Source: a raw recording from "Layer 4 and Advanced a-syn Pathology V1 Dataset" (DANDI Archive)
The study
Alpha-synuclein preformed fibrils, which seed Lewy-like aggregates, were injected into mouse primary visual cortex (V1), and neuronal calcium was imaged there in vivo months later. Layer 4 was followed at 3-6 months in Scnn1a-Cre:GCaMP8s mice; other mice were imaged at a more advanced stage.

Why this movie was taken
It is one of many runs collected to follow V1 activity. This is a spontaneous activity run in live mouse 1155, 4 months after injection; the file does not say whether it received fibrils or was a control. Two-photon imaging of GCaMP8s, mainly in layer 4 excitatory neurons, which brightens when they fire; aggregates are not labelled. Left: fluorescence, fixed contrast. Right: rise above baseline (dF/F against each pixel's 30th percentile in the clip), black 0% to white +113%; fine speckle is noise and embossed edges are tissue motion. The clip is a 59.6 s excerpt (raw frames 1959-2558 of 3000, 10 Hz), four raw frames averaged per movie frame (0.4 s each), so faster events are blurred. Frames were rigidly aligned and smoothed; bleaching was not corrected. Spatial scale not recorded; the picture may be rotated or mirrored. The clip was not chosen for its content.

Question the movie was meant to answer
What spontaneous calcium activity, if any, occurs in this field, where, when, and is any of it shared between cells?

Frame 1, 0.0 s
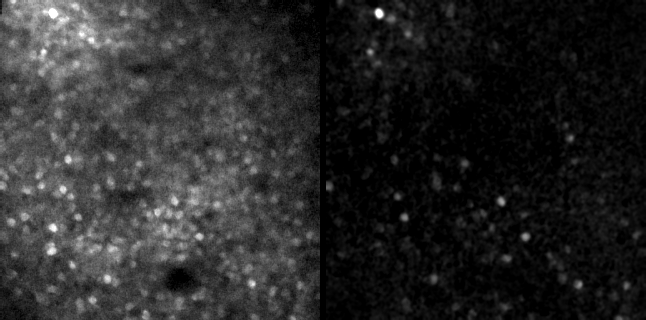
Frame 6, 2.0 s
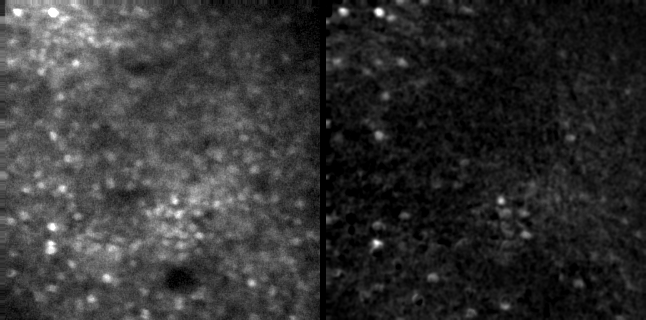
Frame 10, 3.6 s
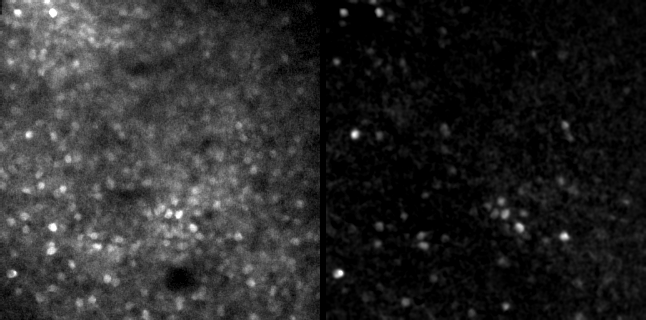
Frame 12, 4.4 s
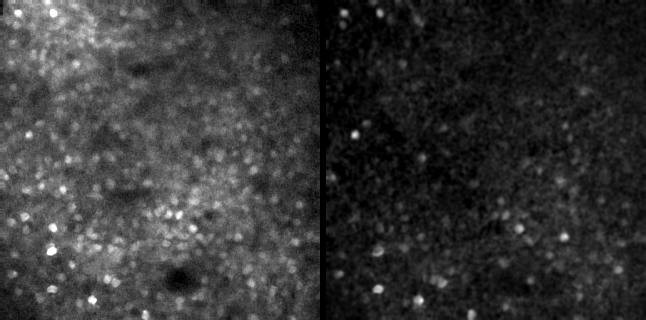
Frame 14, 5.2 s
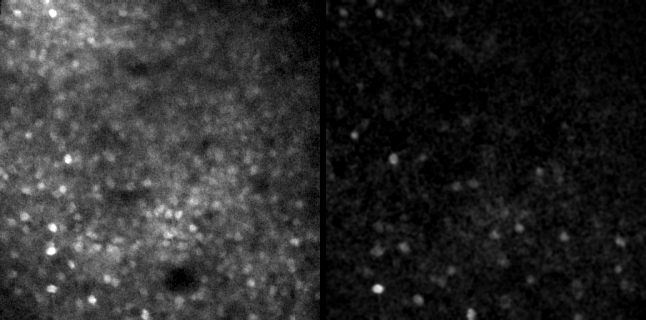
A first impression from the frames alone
Much of the cell set active at 0-4 s returns at 36-48 s, stretched over a longer time. Seen: somata at matching places are bright at 3.2-3.6 s and again at 35.6-45.6 s, although several were quiet in the sampled frames between. Early on, most are bright together within about a second. Later they join over several seconds: far-side soma and pair by 36 s, corner cell by 37 s, side soma by 41 s, cluster by 42-44 s. The adjacent pair between bright neuropil and cluster also glows weakly at 1.6 s and strongly at 44-49 s. The notes link only the corner cell across the two periods. Established: cortical cells can reactivate as recurring ensembles. Inference: a loosely coupled assembly or a returning network state could recur with different timing. The strongest rival is focus: the imaging plane may have been similar in both periods, since the tissue moved near 2 s and drifted from about 35 s. Pairwise correlation is weak overall, but that average would not reveal one recurring set.

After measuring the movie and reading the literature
Most cells bright early brighten again later
Of 24 brain cells that were bright about three seconds into this recording, 20 brightened again half a minute later, but this happened once, each time near a movement of the tissue, so a real recurring cell group cannot be told apart from a movement effect or a small change of focus.

The test that would decide the cause cannot be run: there is no running trace, no z-stack and no full 3000-frame run. What follows is one recurrence in one 60-s excerpt.

Cells in this field change slowly and in groups. One pattern is bright near 3-4 s, a largely different one from 8 to 33 s, and a third builds from 35 s. The first reader saw that the first and third share cells, and for part of the early block that is right: 20 of 24 cells active at 2.8-4 s return at 35.6-48.8 s, when 82 of 171 cells are active; only 2 and 3 of the 24 are active in two equally long middle windows. Cells bright at 0-1.6 s return no more than others (10 of 19), so 'much of the set at 0-4 s' is too wide. Most named cells do peak together early and spread over several seconds later.

A recurring assembly is not shown. When correlated cells are shifted together, the count is borderline (p 0.04-0.09), although the odds ratio is not (p 0.002-0.009), and that window was chosen after viewing. Allowing any window, p is 0.11-0.21. Overlaps as strong turn up in 2 of 4 other movies.

Both episodes also follow the two sustained tissue displacements, and the mean of the 24 cells tracks displacement with a 2-s lag (r 0.63, partly circular by selection). Movement could act on firing or on focus. For focus: smooth slow changes, a lasting offset, and background structure that removes about half of the match. Against focus: off cells remain visible, the median dim soma is unchanged, vessels look alike, and the most stable dark sites show no early-late depth match. Against movement of either kind: late activity outlasts it by over 10 s, pattern changes track displacement significantly in only 1 of 5 movies, and lateral offset does not predict pattern similarity. I give movement of either kind 65%, evenly split, chance 25%, an intrinsic assembly 10%.

Averaging and smoothing may hide order within a second but cannot create overlap 35 s apart; single-plane imaging and rigid alignment could contribute to it. The nearest known result is recurring ensembles in layer 2/3 of visual cortex (PMC8376248); axial movement that alters apparent activity is also known (PMC7318612). The record reports no result. Injection status is unknown, so nothing here bears on alpha-synuclein.

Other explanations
(a) Mainly plane/focus change, about 33% (part of the 65%). For: lasting lateral offset after the second bout (0.73, 0.90 px vs -0.17, -0.57); half of dim somata change >25% between middle and late epochs; slow smooth rises and falls, medians 3.6 and 5.2 s; background follows the pattern. Against: the three points listed above; slow changes also occur in all other movies (rise medians 1.6-2.8 s, fall 4.0-4.4 s); background follows activity in the others too (r 0.79-0.93), so it is not a clean depth gauge.

(b) Mainly movement- or arousal-linked calcium, about 32% (part of the 65%). For: timing, 2-s lag, big rises over visible resting somata. Against: no behaviour trace, long outlasting, 1 of 5 movies significant.

(c) Chance overlap of a few slow patterns in a 60-s excerpt, about 25%. For: PC1 carries 44% of variance, grouped null p 0.04-0.09 on the count, equal overlaps in 2 of 4 other movies. Against: OR p 0.002-0.009 under the same null, for a window chosen after viewing.

(d) Intrinsic recurring assembly independent of movement, about 10%. For: the overlap. Against: n=1, only the 2.8-4 s part returns, both times near movement.

Processing: four-frame averaging and smoothing could blur order within about 1 s and make traces smoother; they cannot create overlap 35 s apart. Rigid alignment leaves non-rigid shifts that could mimic brightness changes; overlap survives local tracking (43/51) but with a higher base rate (124/171). The right-panel 30th-percentile baseline could hide steady cells; I used the left panel, but my Z also uses each ROI's 30th percentile. Single-plane imaging cannot exclude focus. The excerpt starts within the first movement, so its onset is unseen. Excluded: repeated frames and saturation.

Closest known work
Nearest: PMC8376248 (opened as passages): ensembles recur in spontaneous and evoked activity of awake mouse visual cortex, with some cells' activity correlated with locomotion. Same: coactive V1 cells return. Differs: layer 2/3, GCaMP6, running measured, long sessions. Left as new: only one instance in a layer 4 line, with a slower second episode, cause untested.

PMC7318612 (opened as passages): axial shifts of several microns in mouse V1 change intensities and apparent correlation with running; it notes that ~10 um somata change relatively little. Differs: synapses, with a z-stack reference.

PMC5030095 (opened as passages): layer 4 locomotion responses in V1 similar to layer 2/3; excitatory cells largely non-responsive in darkness. Differs: no recurrence; screen state unknown here.

PMC8643497 (opened as passages): fibril-seeded mice have raised spontaneous activity and raised correlation during whisking, not at rest. Differs: layer 2/3 somatosensory cortex, striatal injection, known controls.

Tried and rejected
Tests needed and outcome:
1. Overlap vs independently shifted cells: passed (p<0.001).
2. Overlap vs grouped shifts: borderline on count, passed on OR; failed when any window may match.
3. Overlap after local tracking: holds, less distinctive.
4. Overlap after depth correction: reduced to about 1 SD with all dark sites or dim somata (residual 0.081), not reduced with the stable dark half, which accounts for only 49% of variance. Inconsistent.
5. Other movies: not specific. A scan by pattern r also finds no excess over shifted cells in any of 5 movies, main included (main max 0.25, null 95% 0.56; its null is broad).
6. Full 3000-frame run, running trace, z-stack: cannot be run.

Rejected: reversed replay. The pattern map looks like a backward sweep (rho -0.93, shift p 0.015) but cell-wise order is not significant (rho -0.10 to -0.21, p 0.33-0.57).
Undecided: plateau jitter/dF median 0.10, as in the other movies (0.095-0.145), fits steady brightness or simulated firing near 10-30 Hz depending on decay.

